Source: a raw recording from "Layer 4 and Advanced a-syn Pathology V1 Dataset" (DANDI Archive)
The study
Alpha-synuclein preformed fibrils, which seed Lewy-like aggregates, were injected into mouse primary visual cortex (V1), and neuronal calcium was imaged in vivo months later. One set covers layer 4 at 3-6 months; this one belongs to the advanced-stage set (Thy1-jRGECO1a mice, 11-13 months).

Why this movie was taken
It is one of many runs collected to follow V1 activity, with spontaneous and visual stimulation runs. Live mouse 1215, 13 months after injection; the file does not say whether it received fibrils or was a control. The run is labelled DG, read as drifting gratings; stimulus times are not stored. Two-photon imaging of jRGECO1a, a red calcium indicator in excitatory neurons, brighter when they fire; it does not label aggregates. Left: fluorescence, fixed contrast. Right: same field, dF/F above each pixel's 30th percentile, black 0% to white +56%; fine speckle is noise, embossed edges are tissue motion. Raw frames 35-634 of 1500 at 10 Hz, 4 averaged per frame (0.4 s), 150 frames, 0 to 59.6 s. Frames were rigidly aligned and smoothed in time and space, so brief events are blurred; bleaching is uncorrected. Scale unknown. The clip was not chosen for its content and may be uneventful.

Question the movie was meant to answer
Which cells or regions, if any, change in calcium signal during this visual stimulation run, when, and are any changes isolated or shared across the field?

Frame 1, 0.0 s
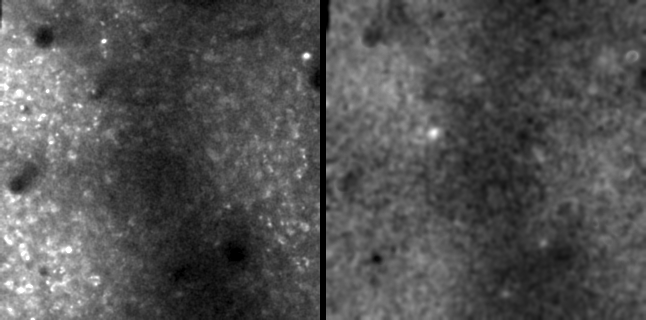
These are excitatory neurons in the primary visual cortex of an ageing, awake-or-resting mouse (its state is not given), expressing jRGECO1a. When such a cell spikes, voltage-gated channels admit calcium, the indicator brightens within a fraction of a second, and the signal decays as calcium is pumped out. Between the cell bodies, dendrites and axons form the neuropil, whose haze reports pooled activity. In healthy V1, gratings drive cells tuned to their orientation and direction, so responses are usually sparse; running or arousal can add shared changes. The run asks whether that pattern persists at 13 months, though treatment is unknown and aggregates are unlabelled.

Now one small site, probably a soma or a process cut across, stands about 50% above its own baseline beside the dim central band, while only a few weaker spots rise elsewhere. A small dark spot low on the brighter flank sits at or near its baseline, so whatever lies there is quieter than its surroundings. Neuropil is raised by roughly a fifth on both flanks, most beside the upper vessel; the band looks lower mainly because dim tissue is damped in dF/F. This could be diffuse activity, but less bleaching at the start is simpler. Blood vessels probably make the round dark gaps, and an overlying vessel may shade the band. One very bright compact body, at the upper outer edge of the dimmer flank, shows only a thin rim in dF/F, so it is not strongly active; lipofuscin or indicator trapped in lysosomes (known in these Thy1 lines, PMC6181368) could explain such constant brightness.

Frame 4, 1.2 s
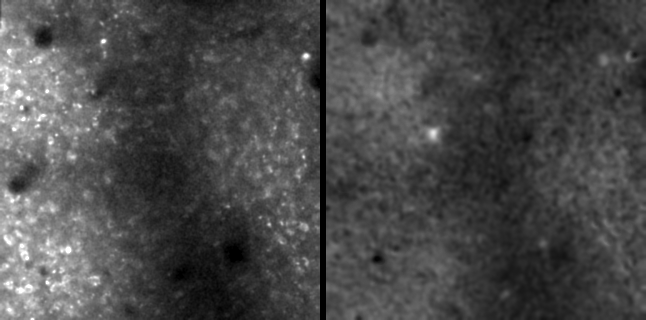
The most active site beside the central band keeps its calcium high throughout this 1.2 s: its excess over the surrounding tissue barely changes, although its dF/F slips a little with the whole field. In Thy1-jRGECO1a mice, V1 responses to gratings fall by half within 0.2 s of their last peak (PMC6181368). The site's persistence therefore suggests continued firing or slow calcium clearance, although temporal smoothing and a small focus shift could also hold it up. Its immediate neighbours do not rise with it, so the signal is local.

The neuropil dims by about 3% on both flanks and in the central band alike. A fall shared this evenly is better explained by early bleaching than by pooled input subsiding in one place. A weak spot near the bright body at the upper outer edge of the dimmer flank becomes more compact, possibly one cell or process with modest activity, and another faint one shows briefly in the upper central band. The bright body's rim has turned into a bright-dark pair and embossed edges appear elsewhere on that flank, so tissue movement makes the spot near it uncertain. No field-wide response appears.

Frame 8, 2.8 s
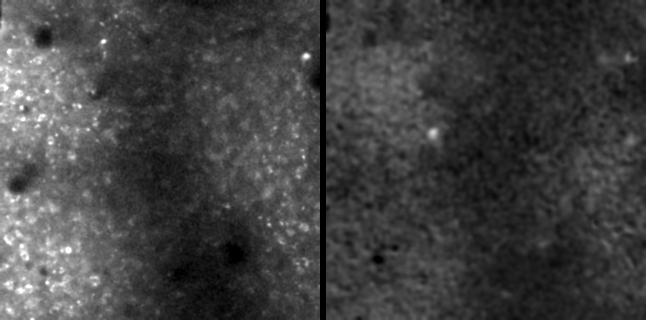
The fluorescence of the whole field keeps sinking, by about 6% since the start, at nearly the same rate on both flanks, in the band and beside the upper vessel. A fall this even is unlikely to be synaptic activity subsiding; early bleaching of the indicator is the simplest cause, and in other work calcium-bound jRGECO1a bleaches within seconds under one-photon light (PMC4846379). Embossed edges spread across the dimmer flank at the same time, so a small shift adds grain there. The patch beside the upper vessel on the brighter flank stays relatively raised, so its excess is local.

The active site beside the central band is still well above its baseline, only slightly smaller and weaker. Nearly three seconds of elevation makes one brief spike burst unlikely; repeated firing, slow calcium handling or a focus offset all remain possible. The weak spot near the bright body fades, and a faint new one appears on the dimmer flank only in the last frame, too brief to call a response.

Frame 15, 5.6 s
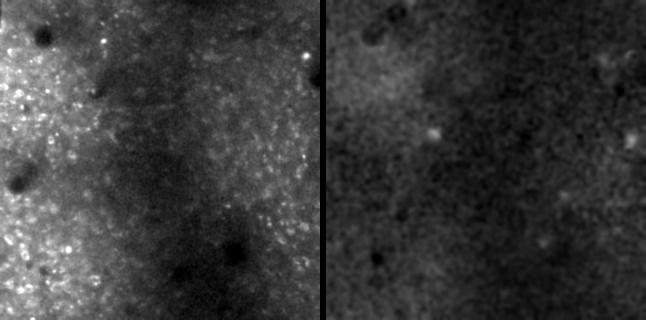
A second site near the outer edge of the dimmer flank now raises its calcium. It stands barely out of the background at 2.8 s, is near its full level by 3.2 to 3.6 s, and is still raised at 5.6 s, so it is a quick rise followed by a plateau, probably in one soma or a process cut across. A rise completed in under a second, about as fast as the smoothing allows, suggests a burst of spikes, and the plateau suggests that firing then continued. The rise outlasts the embossed edges, which are strong from 3.2 to 4.0 s and largely gone by 4.8 s, so brief tissue motion alone is a poor explanation; a lasting depth change is not excluded.

The first site weakens after the second rises, so the two are not firing in step. Without stimulus times, a change of grating cannot be told from spontaneous activity.

The neuropil beside the upper vessel stays raised even after the tissue steadies, while the rest stays low, which favours a local difference over uniform bleaching. Two faint spots elsewhere on the dimmer flank remain uncertain.

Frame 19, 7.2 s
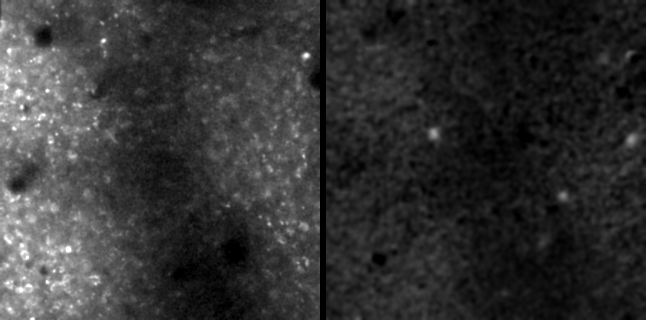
A third neuron, or a process cut across, on the inner part of the dimmer flank now raises its calcium. One of the two faint spots left uncertain at 5.6 s is clear by 6.0 s, strongest around 6.4 to 6.8 s and slightly weaker at 7.2 s. This rise over less than a second suggests a short run of spikes, though smoothing blurs its true onset. The other faint spot does not follow. The second site holds its plateau, and the first regains some of its excess by 7.2 s, so three scattered sites now overlap in time without a common onset.

Meanwhile the neuropil beside the upper vessel loses its raised signal, mostly between 6.4 and 7.2 s. The rest of the field does not drop with it and the tissue barely moves, so a subsiding pooled input to this region is plausible. The vessel's dark imprint weakens too, but that is expected once the haze around it goes. A depth change confined to this region is not excluded. The sites' persistence through this loss argues against a uniform brightness change driving them.

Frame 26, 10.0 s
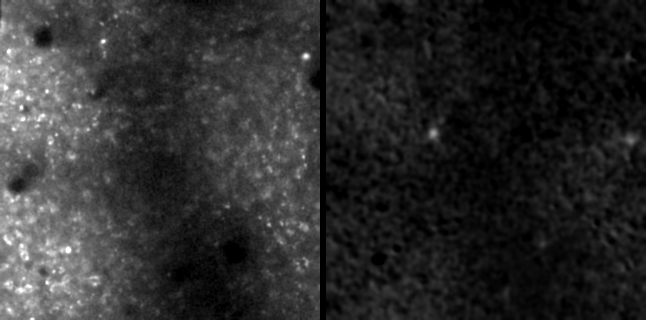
The third neuron, or process, ends its response: its calcium has lost about half of its rise by 8.0 s and reaches its earlier level by about 9.6 s. Raised for three to four seconds in all, with a fall far slower than the indicator's decay after a single spike, it probably fired a short run of spikes that dwindled while calcium was cleared. The second site begins a slow fall after about 8 s and still keeps well over half of its excess at 10.0 s, so it probably keeps firing at a lower rate or clears calcium slowly. The first site remains clearly raised and recovers slightly at 9.6 to 10.0 s, having lost only part of its excess in ten seconds. Sustained firing, poor calcium clearance or a focus offset are likelier there than discrete responses.

The neuropil beside the upper vessel rises again around 8.8 to 9.2 s after an off period of roughly a second and a half, then dips partly by 10.0 s. This return fits fluctuating pooled input; embossed edges spread at 10.0 s, so the later dip may be partly motion. The three sites do not follow this rise.

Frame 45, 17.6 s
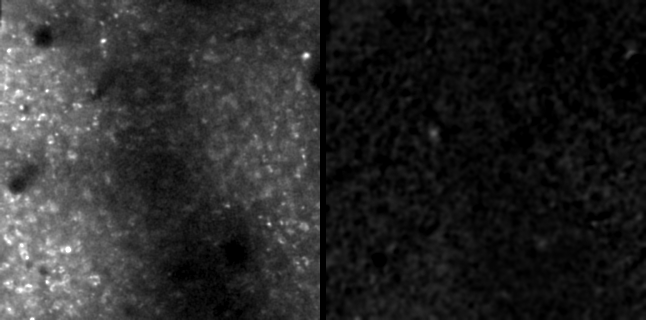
The neuropil beside the upper vessel carries the main change: its signal is back as a broad patch by 11.2 s, keeps a steady excess over the rest of the field of about 6% through 16.4 s, and is gone by 17.2 to 17.6 s. Its slow dimming in between only follows the whole field. Pooled activity in local dendrites and axons could do this, and the smooth haze in the steadier tissue from 12.4 to 16.4 s supports a real regional difference. The loss within about a second, confined to this patch, fits an input switching off better than slow drift, though embossed edges at 17.6 s leave some contribution from tissue movement possible.

The first site loses much of its excess by 15.6 s, then rebounds briefly around 16.8 s before weakening again. A further run of spikes could cause the rebound, which comes as the patch is fading. The long decline is far slower than jRGECO1a's usual decay after a spike burst, so dwindling firing, slow calcium clearance, focus drift or local bleaching are more plausible. The second site fades to background by about 14.4 to 15.2 s. No new cell responds clearly, and the patch and the sites do not change in step.

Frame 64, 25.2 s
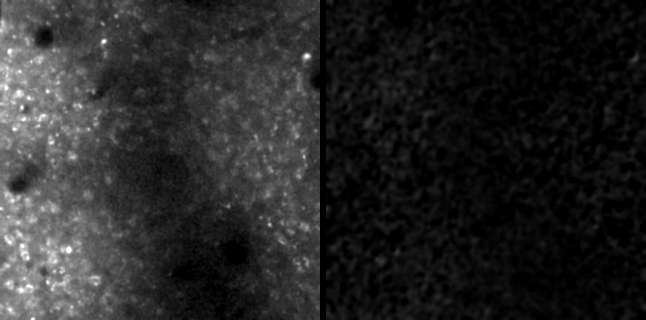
A new neuron low on the brighter flank switches on, just beside a very bright compact body there. Its calcium rises between 19.6 and 20.4 s, and a ring-shaped soma with a darker nucleus comes into view where almost none showed before; it fluctuates but stays raised to 25.2 s. Its dark centre fits an indicator largely kept out of the nucleus, so this is probably a whole cell body. Repeated spiking would explain several seconds of uneven elevation.

The most persistent active site, beside the central band, meanwhile returns to its baseline. Its calcium shrinks from 18.8 s, is faint and elongated at 21.6 s, and is lost between 24.0 and 25.2 s. Firing has probably stopped and calcium cleared, yet a decline drawn out over many seconds has no discrete ending, and the smearing suggests the structure may also be sliding out of focus.

The neuropil beside the upper vessel rises again by 19.6 s, still shows at 21.6 s and has faded by 22.4 s, while the site declines throughout. This repeat, in the same place, fits fluctuating pooled input. Brief haze low in the field and on the outer dimmer flank near 22.4 s comes with tissue movement and does not last. Nothing is shared across the field.

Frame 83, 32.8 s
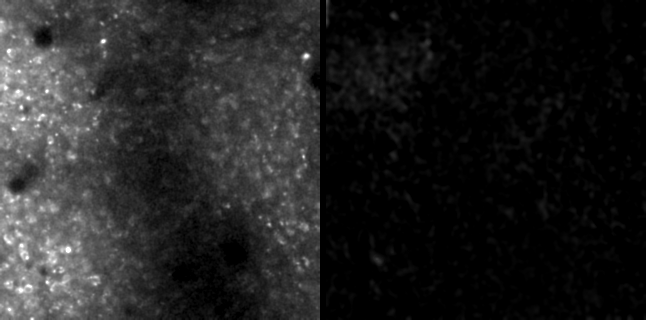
The neuron low on the brighter flank now fires again and gives the interval's clearest local response. Its calcium falls back by 26.4 s, rises from about 27.2 s to a peak near 28.8 s, drops by 30.0 s, and shows a smaller bump around 30.8 s before weakening to a trace by 32.8 s. Rise and fall each take about a second and a half, which fits one run of spikes that builds and stops, with a few more afterwards. It is the same soma that first lit up earlier. Its surroundings do not rise with it.

The neuropil beside the upper vessel is raised at 26.0 to 28.0 s and again at 31.2 to 32.8 s, and is at baseline when the cell peaks, so the two are not driven together. At 30.4 s the patch is off without strong embossed edges, and the tissue keeps its fine texture and position whether the patch is on or off. A recurring pooled input to this one region is therefore likelier than a depth shift, though without stimulus times it cannot be tied to gratings. A spot near the upper vessel at 32.8 s is too new to interpret.

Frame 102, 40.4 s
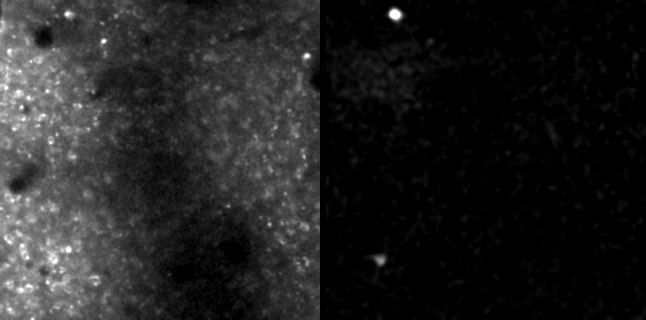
A neuron beside the upper vessel, or a process cut across, fires far more strongly than anything seen so far. The spot that was too new to interpret at 32.8 s was its onset: its calcium climbs most steeply from 33.2 to 34.4 s, passes the +56% dF/F ceiling by 34.0 s and peaks near 35.2 s. In the fluorescence panel the peak is at least 150% above its baseline, and it declines only slightly by 40.4 s. A rise over about two seconds and more than six seconds of high calcium suggest an intense burst followed by repeated firing, though slow clearance could contribute. Its immediate surroundings stay dark, and it holds nearly steady while the nearby neuropil patch fades by 36.4 s and returns at 40.4 s, so neither pooled input nor a depth shift explains it well.

The neuron low on the brighter flank stays weak, with a small rise near 37.2 s, then begins a stronger response at 39.2 s that is clear at 40.4 s. The two cells start seconds apart, so their responses look independent. Without treatment or stimulus times, neither pathological hyperactivity nor grating tuning can be inferred.

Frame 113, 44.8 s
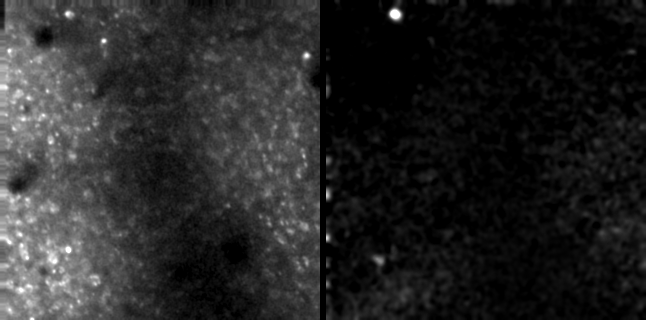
The neuropil signal changes sides: the patch beside the upper vessel persists through 42.4 s and is lost by 43.2 to 43.6 s, then a weak haze spreads over the lower field and the dimmer flank at 44.0 and 44.8 s while the patch's territory stays dark. Alignment is correcting a growing shift at the same time, so the brain is moving. The haze could be a shared rise in synaptic and dendritic activity as the animal moves or becomes aroused, or a tilt or depth change caused by the movement; this clip cannot separate them. The patch's loss coincides with the start of the displacement, so this particular switch is less secure than earlier ones in steady tissue.

The neuron low on the brighter flank reaches its strongest calcium so far near 41.2 s, loses about a third of that excess by 42.4 s, and remains clearly raised at 44.8 s. This fits an intense run of spikes followed by weaker continued firing. The neuron beside the upper vessel stays above the ceiling for more than ten seconds through all this, so its signal remains local. Continued firing is likely, but slow clearance cannot be excluded.

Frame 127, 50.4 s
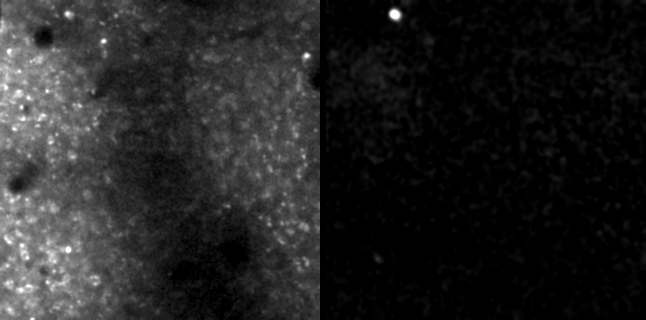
The haze over the lower field and dimmer flank peaks near 45.6 s, weakens by 46.8 s and is largely gone by 47.6 s, just as the brain slides back and alignment needs less correction. Arousal during a movement could raise neuropil activity, but a reversal so closely tied to brain position makes tilt or depth change at least as likely for this haze. A faint patch then returns beside the upper vessel at 48.4 and 50.4 s, in the place where it had switched on and off before without any such displacement, so local pooled input remains a good explanation there.

The neuron low on the brighter flank brightens slightly again to 45.6 s, then falls by 48.0 s, shows a small brief bump near 49.2 s and is only weakly raised by 50.4 s. A few more spikes followed by calcium clearance would fit, but the first rebound coincides with the movement and may partly be focus.

The neuron beside the upper vessel stays above the ceiling, now for over 16 s, and in raw fluorescence keeps about four-fifths of its peak rise. Its signal outlasts the whole displacement and return, so that movement did not create it; sustained firing or impaired calcium clearance remain the main candidates.

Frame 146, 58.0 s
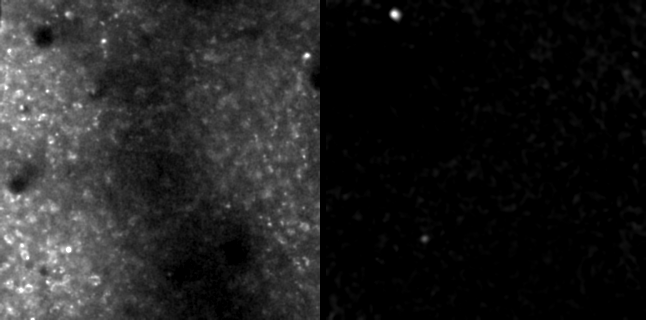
The neuron beside the upper vessel, or its process, is losing calcium after many seconds of high signal. In raw fluorescence its rise above baseline drops from about 120% at 52.4 s to about 75% by 56.4 s and then levels off to 58.0 s, while its dF/F core only now slips below the ceiling. Firing has probably slowed so that clearance outpaces calcium entry, although a focus shift could add to the fall.

A separate site low in the field, where the brighter flank meets the central band, starts faintly at 52.0 s, is distinct by 54.0 to 54.4 s and remains modestly raised at 58.0 s. Weak repeated firing would fit. It lies about a third of the field from the first site, so it is a different cell or process. The neuron low on the brighter flank fades nearly out by 54.8 s, so these signals remain independent.

The neuropil patch beside the upper vessel is lost by 51.6 s and stays off, then weak haze shows lower on that flank around 52.8 s and is gone by 58.0 s. No comparable displacement accompanies this, so either weak pooled activity or a small depth change could cause it.

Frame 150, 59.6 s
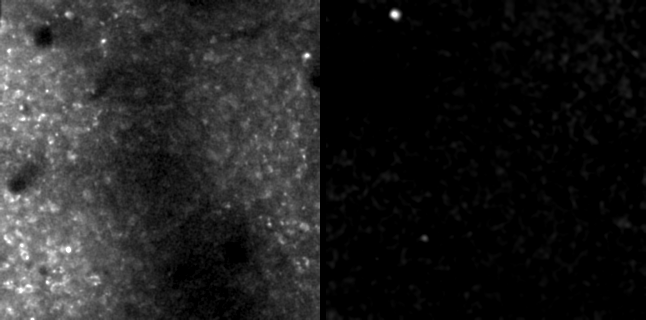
The neuron beside the upper vessel, or its process, holds its calcium at an intermediate level: its dF/F core stays just below the ceiling, its outline barely changes from 58.0 to 59.6 s, and raw fluorescence shows no further fall. The decline that preceded this has therefore paused at about half of the peak rise. Renewed or continued spiking could be balancing clearance, although slow clearance or a lasting focus shift would also fit. This cell has now been high for more than 25 s, and the clip ends before it recovers.

The weaker site low in the field, at the edge of the central band, stays modestly raised to 59.6 s; its small fluctuations are too close to the flicker to call a decay. Faint haze grows on the upper, outer part of the dimmer flank, but it is barely above the grain, so weak pooled activity and a depth shift both remain possible.

Across the minute, the clear cellular calcium changes were isolated and unsynchronised. One neuropil region beside the upper vessel switched on and off repeatedly as a block, but nothing discrete was shared across the field except a brief haze that tracked a brain displacement.

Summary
Excitatory V1 neurons report spiking here through jRGECO1a: calcium enters, the indicator brightens, and the signal falls as calcium is cleared. Most visible structures never respond clearly. One site beside the central band is high from 0 s and fades by about 25 s, with a brief rebound near 16.8 s. A second, on the outer dimmer flank, rises within a second around 3 s, holds to about 8 s and fades by about 15 s; a third is active from about 5.6 to 9.2 s. A ring-shaped soma low on the brighter flank is quiet for its first 20 s, then responds at 20 to 26 s, around 28.8 s, and from 39.2 to 47.6 s. The strongest neuron, or process, rises near the upper vessel around 33 s, peaks near 35 s, loses about half of its rise by 56.4 s and is still high at 59.6 s. A weak site low in the field, at the edge of the central band, is active from about 52 s. Neuropil beside the upper vessel switches on and off as a block. Whole-field fluorescence falls by about a sixth, mostly in the first 10 s. This is probably mainly bleaching: the fine texture stays the same, and four runs filmed later after recording onset fall by only about 5% or not at all.

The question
The movie answers this partly. A few small sites change calcium, and their clear changes are isolated and unsynchronised. The 0.0 and 5.6 s frames show the first site, joined by the second; 28.8 s shows the low soma active alone; 44.8 s shows it with the vessel-side neuron; 59.6 s shows the vessel-side signal persisting beside the weak late one. One region changes as a block: the neuropil beside the upper vessel is raised at the start, most of 9 to 16.4 s, 19.6 to 21.6 s, 26 to 28 s, 31.2 to 35 s, 40 to 42.8 s and weakly near 48 to 51 s. No discrete response is shared across the field. The early decline is shared but nonspecific, and the haze at 44 to 47 s accompanied a brain displacement, so weak shared activity is not excluded. Without stimulus times, grating responses and tuning cannot be judged; nor can treatment effects.

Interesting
First, the vessel-side cell or process stays high for more than 25 s while its surroundings remain dark. This could mean sustained firing or impaired calcium clearance. In another fibril-seeded model, somatosensory neurons were more active but their calcium kinetics were unchanged (PMC8643497), which would lean towards firing if this mouse received fibrils. I am confident in its persistence, not its cause. The remaining recording and targeted electrophysiology would separate these; comparing controls and post-mortem phospho-synuclein staining would test any link to pathology.

Second, the neuropil block beside the upper vessel gains and loses about 5% within roughly a second, at least six times, always in the same place. Most switches came without marked displacement, and vessel darkness and fine texture were the same on and off, so pooled local input, perhaps retinotopic visual drive, is likelier than depth change, with moderate confidence. In healthy V1, gratings drive neuropil more reliably than nearby somata (PMC5519560). Stimulus times, retinotopic mapping, running or pupil records and a static reference channel would test this.

Third, many compact bodies stay bright with little sustained dF/F. Indicator trapped in lysosomes is known in V1 and in Thy1-jRGECO1a lines, where it weakens functional signals (PMC4846379, PMC6181368), and lysosomal autofluorescence increases with age in mouse cortex (PMC10067636); quiet cells with high expression remain possible. Confidence is moderate. Spectral imaging and LAMP1 staining could distinguish them.

